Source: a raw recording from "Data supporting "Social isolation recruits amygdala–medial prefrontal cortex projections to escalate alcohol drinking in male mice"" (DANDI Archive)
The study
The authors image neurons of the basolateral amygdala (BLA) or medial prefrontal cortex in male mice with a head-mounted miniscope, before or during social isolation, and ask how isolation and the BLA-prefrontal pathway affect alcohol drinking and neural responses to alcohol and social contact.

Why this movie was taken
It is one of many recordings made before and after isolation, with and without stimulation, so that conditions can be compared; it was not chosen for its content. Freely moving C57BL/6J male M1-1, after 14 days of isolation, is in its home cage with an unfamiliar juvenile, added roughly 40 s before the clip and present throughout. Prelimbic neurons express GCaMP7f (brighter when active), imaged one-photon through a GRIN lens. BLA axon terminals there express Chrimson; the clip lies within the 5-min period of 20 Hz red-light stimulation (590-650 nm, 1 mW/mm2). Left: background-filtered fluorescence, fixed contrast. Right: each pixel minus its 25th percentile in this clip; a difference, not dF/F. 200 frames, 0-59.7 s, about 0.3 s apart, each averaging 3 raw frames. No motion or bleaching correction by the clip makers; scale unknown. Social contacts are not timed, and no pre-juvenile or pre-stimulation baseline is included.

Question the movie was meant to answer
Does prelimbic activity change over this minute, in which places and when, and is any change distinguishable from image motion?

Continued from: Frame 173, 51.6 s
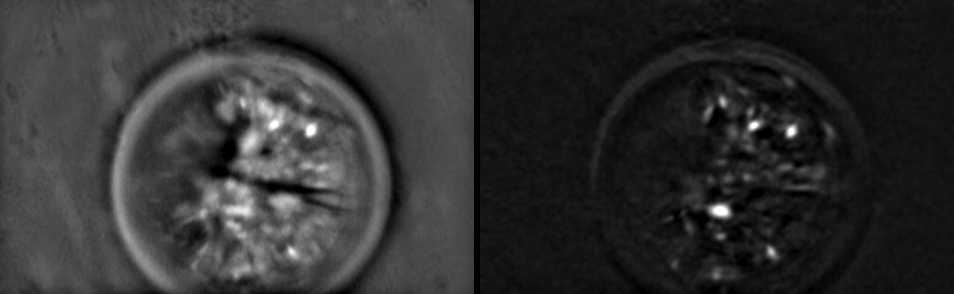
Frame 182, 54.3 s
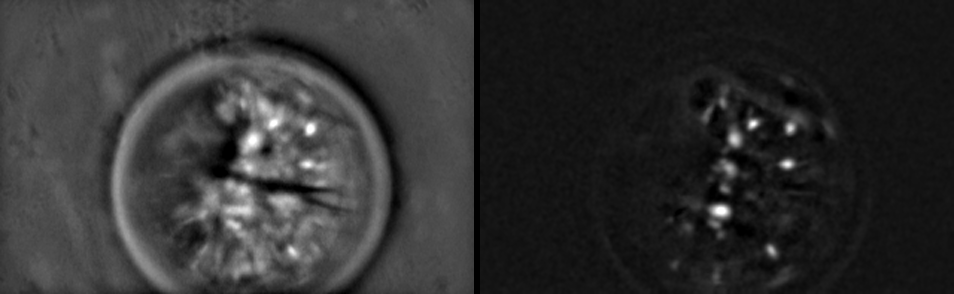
Prelimbic activity turns over again: the near-synchronous pair winds down as cells on both sides of it join in. Both members stay bright at 52.2-52.5 s, when the rim ghost and vessel streaks are weak, so their late sharpening now looks like activity. They then lose calcium together through 54.0 s, which fits shared drive easing.

Toward the lens edge, a compact cell just above the vessel, the lower partner in the 15 s pair, rises from 51.9 s, peaks around 52.8 s and eases to about two-thirds by 54.3 s. Its fast rise and slow, incomplete fall suggest a strong burst followed by tapering firing. Beside the pair's inner member, a softer, probably deeper cell climbs more slowly from 52.2-52.5 s and stays up. The curved band by the vessel also re-forms from 53.1 s, with a small spot below it by 54.0 s, so those cells or processes probably fire again.

The strong cell below the vessel holds, easing only slightly. A pale diagonal band and dark pocket near the upper edge at 54.0-54.3 s could reflect focus or tissue shift.

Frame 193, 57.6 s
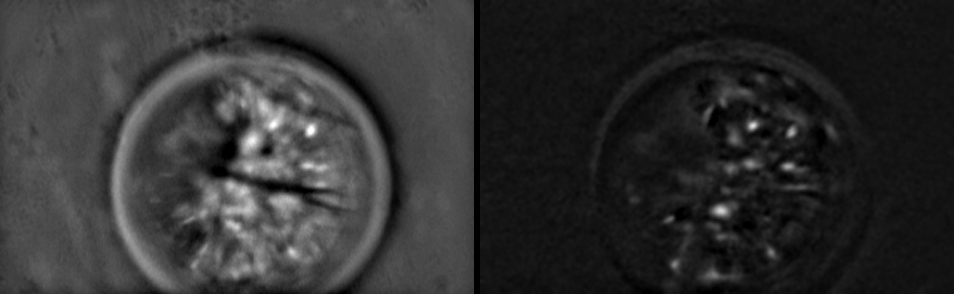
Prelimbic activity mostly winds down here, with cells losing calcium at different rates. The strong cell below the vessel stays high to about 55.5 s, then eases, while a lobe adjoining it appears between 55.5 and 56.1 s as a separate, smaller rise. The softer cell beside the pair's inner member fades steadily, and the curved band shrinks to a weak spot. The pair separates: its outer member rises again to about 55.2 s before fading, while the inner one declines little, so shared drive no longer fits as well. The cell just above the vessel toward the lens edge holds its calcium to about 56 s, then declines.

A small cell below the vessel starts up at 54.3 s, peaks at 54.9 s, falls by nearly half by 55.8 s and is nearly gone by 56.7 s, one of the briefer bursts here though slower than a single-spike GCaMP7f transient.

These declines begin while the rim ghost is weak, favouring reduced firing. From 56.4 s the ghost and vessel streaks grow, so new spots along the vessel and in the dim flank at 57.6 s may be displacement. A compact spot at the lower margin beside the flank brightens more than such a shift would predict, so activity is possible there.

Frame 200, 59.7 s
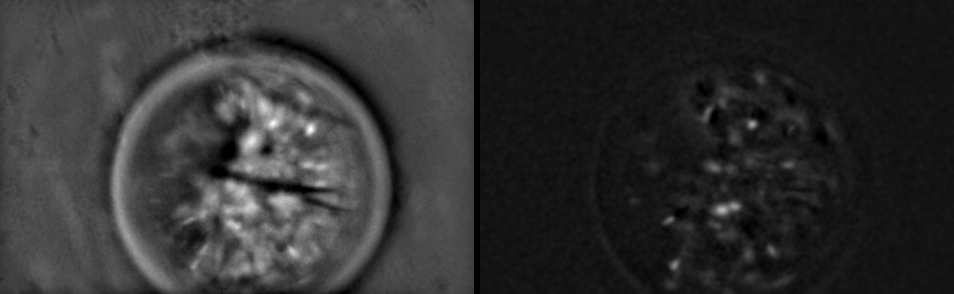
Prelimbic activity thins out as the clip ends, but a renewed burst begins beside the strong cell below the vessel. The strong cell eases, while the lobe adjoining it, which first rose at 56 s, gains calcium again from 59.1 s and nearly matches it by 59.7 s. Their opposite courses, with the rim ghost weak, suggest two separately driven cells.

Between the vessel and the upper edge, the pair's outer member fades almost completely, whereas the inner one only weakens. Along the vessel, most spots decline as one toward the dim flank brightens from 59.1 s. Near the lower margin, a cell appears at 58.5 s, peaks at 58.8 s and falls to about 60% by 59.4 s, probably a brief burst; the compact spot beside the flank persists without the ghost, supporting activity there. Other lower-margin and dim-flank gains shrink as the tissue settles, consistent with displacement.

Over the minute, activity changed locally and asynchronously, often separably from motion, but without a baseline neither BLA stimulation nor the juvenile can be credited.

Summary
Prelimbic neurons integrate BLA glutamate, local inhibition and other inputs, and GCaMP7f reports the calcium that enters when they fire. Throughout this minute, 20 Hz terminal stimulation and a juvenile's presence overlapped, yet activity moved among scattered cells or tight clusters instead of rising everywhere. Many sites fired more than once: of 33 followed, 23 showed at least two onsets. The clip opened with calcium high in the forked upper group and a lower-margin pair. An arc near the top then rose and declined after about 6.3 s. One bright upper cell burst near 8, 15, 21-29, 42-44 and 47-56 s, and fell below its own usual level in between, at about 32-41 s. A strong core beside the dim flank fired at 11-15 s and again from 28 s, joined by neighbours at 32-33 s. Activity moved to cells below that row at 37-42 s, as a cell below the fork burst again. A strong cell below the vessel rose at 49-51 s and eased after 55 s, as its adjoining lobe rose at 56 and 59 s. Rises held for several seconds suggest repeated firing; briefer flares suggest short bursts.

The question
Partly. Prelimbic activity does change, locally and asynchronously, on both sides of the central vessel. Tissue in the field as a whole shifts by less than about a tenth of a cell's width, somewhat more near the vessel, and opposite to the lens rim, so the rim ghost marks when motion occurs but overstates its size. Uniform motion of this size would produce only a small fraction of the strongest rises. The clearest cases are the core at 11.7-12.9 and 28.5-30.0 s, the fork's prong at 7.5-8.7 s, the row persisting at 34.5 s, the cell above the vessel at 39.0-40.5 s, and the strong cell at 49.8-51.3 s. Vessel streaks, dark pockets beside the vessel, and a spot near the lens edge that steps up at 32.7 s and down at 34.5 s with the tissue remain ambiguous. A recording from another isolated mouse on a day without stimulation shows similar staggered turnover, so this pattern alone is no signature of BLA drive. Without a baseline or timed contacts, these changes cannot be assigned to BLA input or social contact.

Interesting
1. Strong firing recurs at fixed sites under ongoing stimulation: the core fires twice, about 16 s apart, and the bright upper cell cycles between bursts and a silence of several seconds. Slow gating by inhibition, network state or behaviour could explain this. I am fairly sure the sites recur, but not of the cause. Longer motion-corrected recordings, aligned to behaviour with light on and off, would test it.

2. Cells start together and then separate, as at 14-21 s and 47-57 s, and the bright upper cell belongs to both pairs. Shared transient input is possible, but onsets within 0.6 s of each other were no more common across the 33 sites than after random time shifts (64 pairs against 59 expected, p about 0.27), so coincidence is enough. Synchrony confined to a few cells would escape this test. Longer traces, then two-photon imaging of the same type of circuit with interneurons labelled, would settle it.

3. The lower-margin pair is bright at 0 s and declines smoothly over about 20 s, without steps matching the tissue's movement. This could be the tail of a response to juvenile entry or stimulation onset, or adaptation; slow focus drift remains possible. The forked group does not share this course, since its prongs fire again at 7.5 and 11 s. Confidence is low. Recording across both onsets separately, with empty-cage and opsin-free controls, would distinguish these.

